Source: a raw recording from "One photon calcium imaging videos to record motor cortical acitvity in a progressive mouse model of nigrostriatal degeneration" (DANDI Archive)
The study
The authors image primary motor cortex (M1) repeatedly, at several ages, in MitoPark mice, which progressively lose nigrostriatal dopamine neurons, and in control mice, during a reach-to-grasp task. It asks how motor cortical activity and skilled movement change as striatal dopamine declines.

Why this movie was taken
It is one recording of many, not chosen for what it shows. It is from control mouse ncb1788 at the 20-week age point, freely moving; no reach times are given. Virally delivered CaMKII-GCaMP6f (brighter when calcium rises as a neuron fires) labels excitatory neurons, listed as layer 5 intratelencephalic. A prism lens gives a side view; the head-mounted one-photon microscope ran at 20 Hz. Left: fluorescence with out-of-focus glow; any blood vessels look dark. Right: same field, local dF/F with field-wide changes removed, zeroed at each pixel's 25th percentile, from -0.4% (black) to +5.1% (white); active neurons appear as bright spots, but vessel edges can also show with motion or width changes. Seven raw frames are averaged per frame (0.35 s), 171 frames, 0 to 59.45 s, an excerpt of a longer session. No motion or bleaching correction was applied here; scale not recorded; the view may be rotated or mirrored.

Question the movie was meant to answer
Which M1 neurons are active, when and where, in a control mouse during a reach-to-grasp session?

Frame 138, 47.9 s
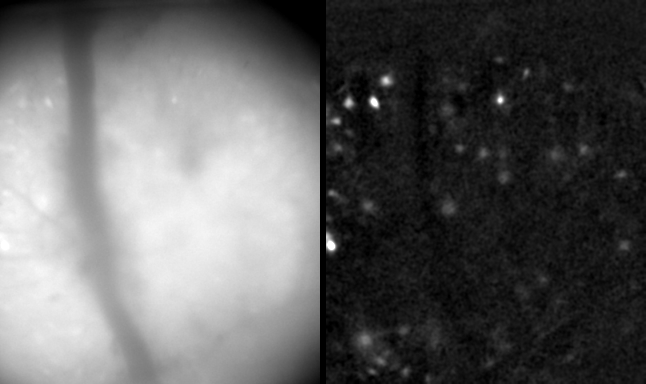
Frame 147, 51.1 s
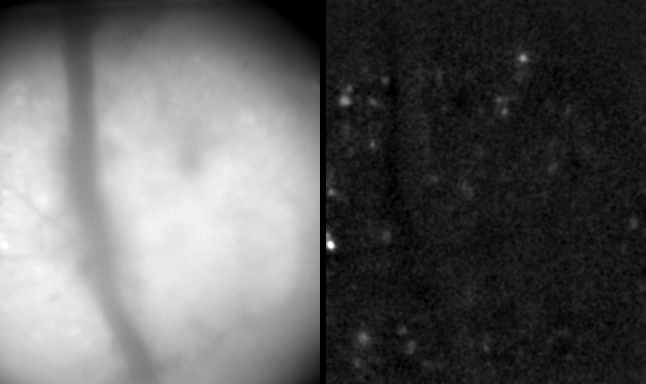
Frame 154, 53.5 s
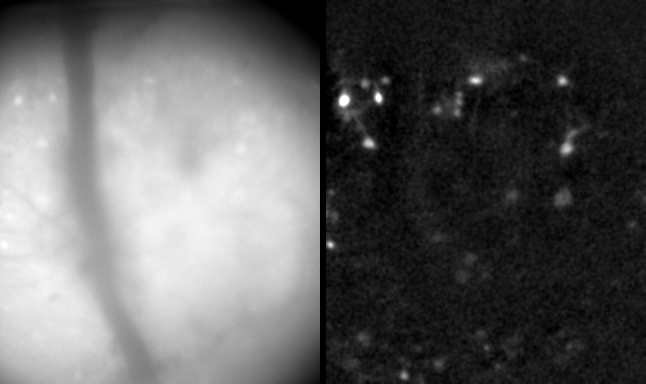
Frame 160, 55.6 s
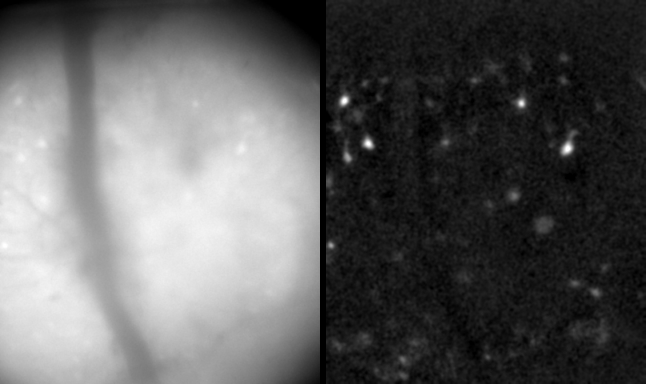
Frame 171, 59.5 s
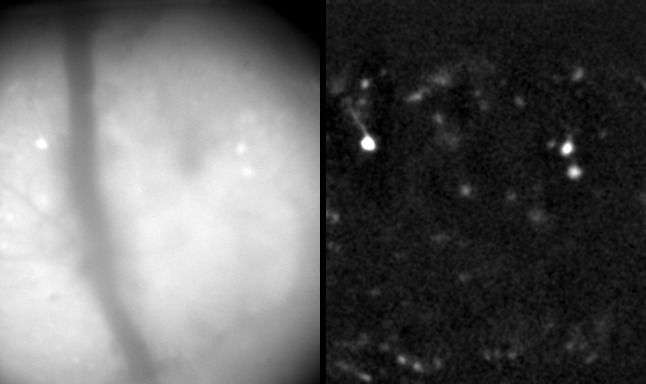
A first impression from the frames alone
Process and soma brightness of one neuron do not keep a fixed ratio. Seen: at 52.5-53.5 s the process is visible while the soma is only moderately bright. At 55.6-56.0 s the soma looks at least as bright but the process has almost gone. By 57.7-59.5 s both are bright again, although the outermost neuron is dim. A simple rule that the process appears once the soma passes a brightness level does not fit. Inference: the dendrite may receive local input or be invaded variably by spikes, or it may simply clear calcium faster while the soma holds residual calcium. Alternatively, the early process signal may partly belong to, or be scattered from, the very bright outermost neuron. Known from other work: dendritic and somatic calcium in layer 5 neurons can partly decouple.

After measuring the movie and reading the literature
A neuron's branch dims faster than its body
In one mouse motor-cortex neuron, the glow of a thin branch beside the cell body was not a fixed fraction of the body's glow during one burst; it fell proportionally more in 3 of 4 dips, as faster-clearing thin branches would, but a bright neighbouring cell could account for its extra early glow.

A neuron near the left edge fires for about seven seconds at the end of the clip, and a thin process runs from it up and left. The first reader said the two do not keep a fixed ratio and that the process fades, then returns. One neuron and one burst carry this claim, and only part of it holds.

Against it first. After the dip the ratio hardly changes (0.103, then 0.126), so the 'return' is the soma rising again. And subtracting a fitted share of the bright outer neuron removes the early excess in all 18 measurement variants.

What is seen: in the unsaturated left panel the process carries 0.26 of the soma's change at frames 152-154 and 0.10 at 160-161. The gap is present in 18 of 18 variants, exceeds all 87 control-ray measurements, and is reached by 1 of 116 surrogates free to choose their windows. Those surrogates overlap, with about six independent stretches.

Cause is untested. Thin processes clearing calcium faster is the leading reading. The process falls proportionally more in 3 of 4 soma dips here and 5 of 6 in a similarly placed neuron of the same mouse at 14 weeks, perhaps the same cell. A faster-process filter wins clearly there (9.8 AIC units) but not here in unsaturated frames, and it predicts only a third of the early gap.

The outer neuron is the strongest rival. Active alone it left no ridge in 8 frames, and the early ridge is as thin as later, which argues against simple scatter; an unresolved neurite or glow is still possible. Motion and focus are weaker: the shift term is not significant, soma width is steady, and a neighbouring thin process is sharp when this one dips.

Processing: averaging seven frames acts equally on both compartments, so it is unlikely to create opposite changes, but it hides sub-0.35 s order. One-photon projection mixes depths and could add a neighbour's signal; this is the live artefact. The excerpt ends mid-burst, so the final decay is unseen. Baseline choice and blur subtraction do not explain the gap: the left panel and local flanks give it with or without soma background subtraction.

The source passages read analyse cell traces and mention no dendritic measurement. Francioni et al. state that layer 5 somatic calcium kinetics are slower than dendritic ones. What remains is a likely ordinary effect plus an early excess that may be a neighbour's.

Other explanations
1. A neurite, glow or scatter linked to the outer neuron adds to the early process signal (about 0.30).
FOR: its subtraction abolishes the early gap in 18 of 18 variants; it raises R2 from 0.71 to 0.86, matched by 1.8% of circular shifts; the excess sits at its peak (153-155); diffuse glow nearby at 154-158.
AGAINST: when the outer neuron is active alone (8 frames, mean 2.3%) the process is -0.05 +/- 0.06, where about 0.2 was predicted; the frames are few and the outer neuron was 7-8% during the excess, so a nonlinear or separate neurite survives. The early ridge is as thin and on the same line as later.

2. Focus or motion (about 0.1).
FOR: lateral shift correlates with fast process changes (r = 0.47).
AGAINST: shifts under 0.25 px; not significant against circular shifts (P = 0.07, 0.15; 0.68 at 14 weeks); soma width steady; another cell's thin process is sharp in frame 160. Gap the same with and without correction.

3. Variable spike invasion or local dendritic input (about 0.1).
FOR: excess beyond the kinetic filter; process rises while soma dips, 151-153.
AGAINST: 1 event, removed by outer-neuron subtraction, no voltage.

4. Saturation or noise alone (under 0.05): unsaturated left-panel data and surrogates argue against it.

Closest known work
Nearest opened: PMC6974354 (Francioni 2019; passages). Same: GCaMP6 in layer 5 somata and dendrites of awake mice; states that calcium rise and decay are slower in soma than dendrites, compartments are highly correlated, about 40% of somatic events attenuate toward the tuft. Differs: two-photon, sparse labelling, visual cortex, head-fixed. Left as new: nothing established, only the setting (one-photon prism, freely moving, M1) and an early excess that may be a neighbour.

PMC13537764 (frontal L5 ET tuft and soma), opened (passages). Same: treats compartment differences in calcium kinetics as something to deconvolve. Differs: GCaMP8m, two-photon.

PMC2034355 and PMC10153397: search abstracts only, not opened. Beaulieu-Laroche 2019 is cited within PMC6974354; not found in the searches.

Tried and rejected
Saturated right-panel soma: replaced by the left panel. Fixed lag: lag 0 fits best. Soma plus raw derivative: little gain, R2 0.77 vs 0.75. Right-hand neuron as a second case: first mask misplaced on the soma (discarded); corrected, its ratio goes from 0.2-0.6 (f152-157) to about 0 (f164 on) while the soma stays bright, but the oval spot may be another cell, so not counted. Early main-movie event, frames 39-43: near noise. Distal fork: ridge moves off line, diffuse glow persists when the process dips. Clearance as full cause of the early excess: rejected, it predicts a third.

